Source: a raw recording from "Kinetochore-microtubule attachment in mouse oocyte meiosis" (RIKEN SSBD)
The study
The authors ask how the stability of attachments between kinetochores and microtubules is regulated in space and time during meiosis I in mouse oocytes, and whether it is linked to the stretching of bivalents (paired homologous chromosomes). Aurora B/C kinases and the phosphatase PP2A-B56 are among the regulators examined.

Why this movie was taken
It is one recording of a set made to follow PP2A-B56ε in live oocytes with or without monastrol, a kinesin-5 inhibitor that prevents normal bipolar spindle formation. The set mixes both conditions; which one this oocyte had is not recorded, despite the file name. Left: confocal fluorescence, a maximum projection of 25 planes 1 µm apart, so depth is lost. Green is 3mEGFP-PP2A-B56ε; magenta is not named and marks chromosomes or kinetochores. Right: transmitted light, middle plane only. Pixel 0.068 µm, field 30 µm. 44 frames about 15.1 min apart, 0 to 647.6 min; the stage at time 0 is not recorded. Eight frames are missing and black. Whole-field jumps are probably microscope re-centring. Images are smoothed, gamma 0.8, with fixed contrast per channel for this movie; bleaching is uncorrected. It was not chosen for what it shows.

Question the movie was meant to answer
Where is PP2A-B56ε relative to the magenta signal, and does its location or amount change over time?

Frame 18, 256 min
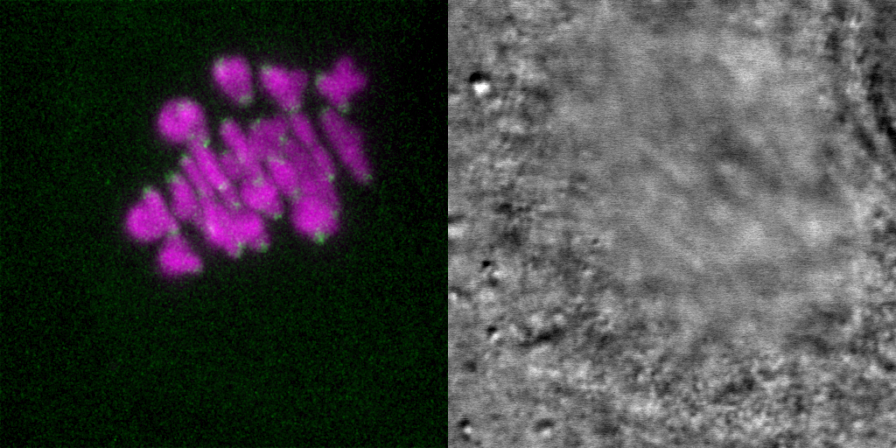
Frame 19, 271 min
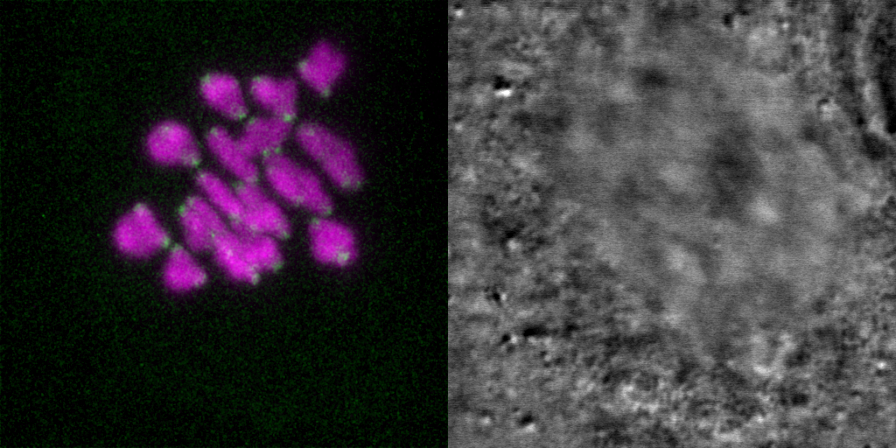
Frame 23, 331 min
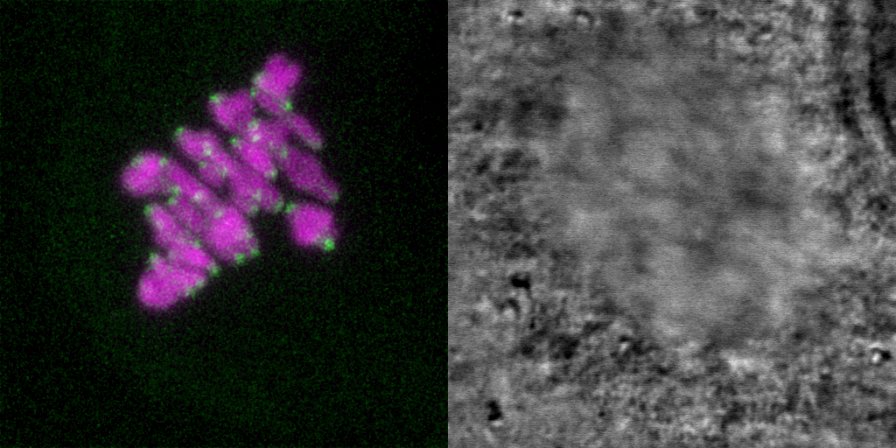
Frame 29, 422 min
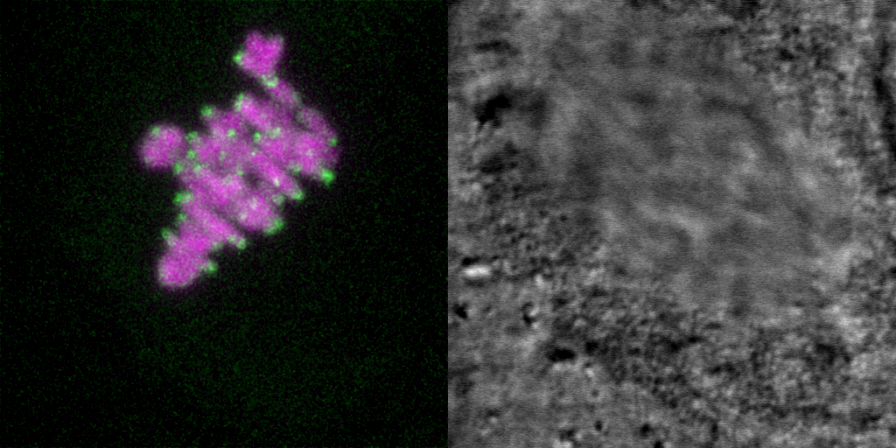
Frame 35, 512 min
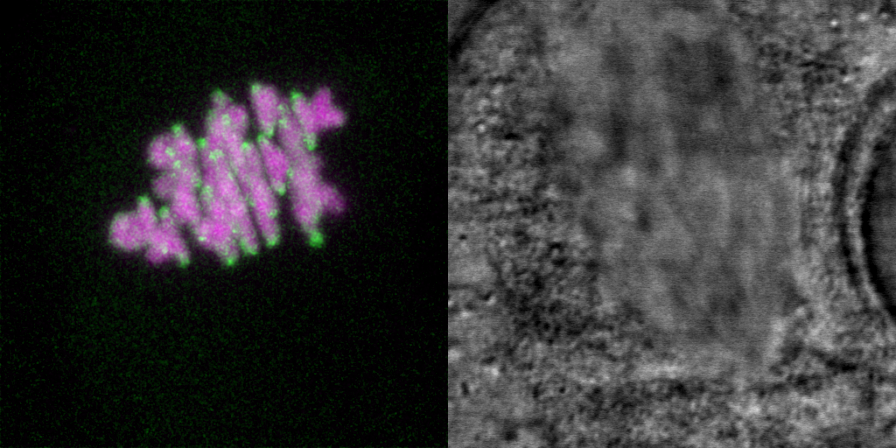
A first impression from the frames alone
A diffuse PP2A-B56ε pool accumulates on the arms for hours, continuing after the kinetochore-end foci have levelled off. Seen: arms turn from almost purely chromatin marker at 256 min to a clear mixture by 377-422 min, and deepen further to about 630 min. The notes measured about a tenfold rise in excess over cytoplasm, against about a fifth for the chromatin marker, and tip contrast flat from about 407 min. Two kinetics on the same chromosomes suggest two recruitment modes. Established: Sgol2, which binds PP2A, normally leaves the arms by metaphase I. Inference: the oocyte may retain or reload a cohesin-protecting pool on arms, or the overexpressed fusion may spill onto low-affinity sites once tip sites fill. The latter predicts arm growth after tip saturation, which is the order seen, although display saturation limits the tip reading late on.

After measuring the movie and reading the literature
A phosphatase slowly coats whole chromosomes before anaphase
In three of four mouse egg cells filmed, a tagged form of the phosphatase PP2A-B56ε first gathered at kinetochores and later spread over the chromosomes, strongly in two and weakly in one; in the two that divided, this coat was lost around the time the chromosomes separated.

The tests that would fix a cause (Cdk1 inhibition, a dose series, endogenous B56ε, raw single planes) could not be run here. What follows is localisation, not mechanism.

While a mouse oocyte prepares for anaphase I, PP2A-B56 loads onto kinetochores. The reader noticed that in this oocyte the tagged B56ε also spreads over the chromosomes. That is correct. Arm signal above cytoplasm rises tenfold from 256 to 633 min while the chromatin marker rises 28%, and the rise survives in thin chromatin away from foci. Focus contrast levels off near 407 min, although the foci keep brightening in absolute terms because they stand on the rising arm level.

A late coat appears in three of four oocytes: strong in L11 and L10, weak in L7, absent in L2, whose kinetochore signal peaks early and declines. In the two timed, arms lag foci by about two hours, though in L11 this depends on where the movie ends. In both coated oocytes that divided, the coat is lost across anaphase (L10 0.59 to 0.10 to 0.02; L7 0.19 to 0.04). In the one followed far enough it returns in meiosis II.

Several measurements limit the story. The coat is flat for about 90 min before anaphase in both dividing oocytes, so it does not simply grow as long as metaphase lasts. At matched times oocytes differ more than twofold. Pre-anaphase fading in L10 rests on about one frame. Texture correlation with chromatin is modest, green is relatively stronger at the rim, and a halo outside chromatin grows.

Could the projection produce it? The movies are smoothed maximum projections. Overlap, unmasked dim foci and compaction may inflate the rise and blur its shape, so surface, bulk and axial binding are not cleanly separable. They do not explain a tenfold rise in thin regions, near-zero signal early under equally bright magenta, or loss at anaphase. Frames are 15 min apart with gaps, so loss cannot be ordered finely against separation.

An axial Sgo2 pool is not supported, but weakly excluded. Overflow of an overexpressed fusion remains a serious rival; release at anaphase argues only against a purely passive form. The best inference is binding gated by M-phase state. The nearest paper opened, PMC4703885, shows Cdk1-dependent PP2A-B56 recruitment to Repo-Man in mitosis, reversed in anaphase. What remains new is delayed loading over hours in oocytes. The source abstract reports progressive recruitment to kinetochores only; its full text and Figure 4A were not reachable and may show the coat.

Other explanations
These are not all mutually exclusive.

1. Overexpression: the fusion occupies low-affinity chromosome sites once kinetochores fill. About 40%, untested. For: arms rise as focus contrast levels off. Against a purely passive form: arms begin rising while foci still grow, and the signal leaves at anaphase although chromatin remains. The fall in cytoplasmic green (15 to about 7 units) is weak evidence, because bleaching is uncorrected and new translation is unknown.

2. Cohesin-axis Sgo2-PP2A pool (first reader's idea). About 15%. For: human B56ε localises with Sgo2 at mitotic centromeres (PMC6398977); Sgo2 can lie along axes in hybrid oocytes with high Bub1 activity (PMC12871464). Against: no axial line (weak because of projection and smoothing); L10 divides after a ratio of 0.77. L11, with most signal, had not divided by 648 min, so a delay effect is not excluded.

3. Magenta bleed-through. Under 3%. Against: magenta 131-151 with near-zero arm green at 15-120 min; after anaphase in L10 magenta 99-127 with green 4-10; L2 has magenta without a coat.

4. Blur, projection overlap, unmasked dim foci, compaction, or shallower depth. Under 7% for the whole effect; may inflate the late rise (magenta +28%) and the early 200-300 min part. Against as sole cause: persists in thin regions more than 8 px from foci and along single bivalents.

5. Bleaching or display scaling. Under 2%: bleaching lowers signal; contrast is fixed within each movie.

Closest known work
NEAREST, PMC4703885 (opened, passages): Cdk1 promotes PP2A-B56 binding to the chromosome scaffold Repo-Man in prometaphase, reversed in early anaphase. Same: a chromosome-associated PP2A-B56 complex, on in M phase and off at anaphase. Left as new: live, delayed, chromosome-wide loading of B56ε over hours in mouse oocytes, and reloading in meiosis II (one oocyte).
PMC5268449 (opened): Kif4 moves from spindle to chromosomes and kinetochores late in mouse meiosis I; authors suggest it could recruit PP2A. Differs: mainly kinetochore, no PP2A imaging, and on the spindle in MII, which fits the reloading in L7 poorly.
PMC12436617 (opened): Sgo2 and PP2A at oocyte centromeres increase from early to late prometaphase I. Differs: centromere only in passages read.
PMC7787666 (opened): B56/PP2A on midbivalent, kinetochores and some chromosome-associated signal in C. elegans oocytes. Differs: organism, pattern, minutes not hours.
PMC6398977 (opened): B56ε is a centromere isoform in HeLa. PMC12871464 (opened): SGO2 on axes in hybrid oocytes, not B56.
PMC3816256 (opened) and PMC5612927 (opened): Sgo2-PP2A in oocytes at kinetochore or centromere. PMC7072534 (opened), PMC12357305 (opened): reviews; PMC7363986 (opened). No chromosome-wide oocyte B56 pool in passages read.
PMC7108865 (not opened; abstract): electrostatic motif helps KIF4A bind B56.

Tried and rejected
Bleed-through, overlap, saturation and focus-proximity checks did not explain the signal; the same measure returns near zero early, after anaphase, and low values in L2. An axial pattern was sought and not found. Claims dropped on re-check: that the coat grows for as long as metaphase lasts (flat before anaphase in L7 and L10), that L7 was only starting to load at anaphase, and that magenta was unchanged at anaphase (it fell modestly). Dose dependence was not tested: contrast differs per movie. L2 is kept as a non-repeat; that it is another probe or treatment is a guess. A guessed id for the Tang 2016 paper opened an unrelated one. No tool calls were left to run more tests.

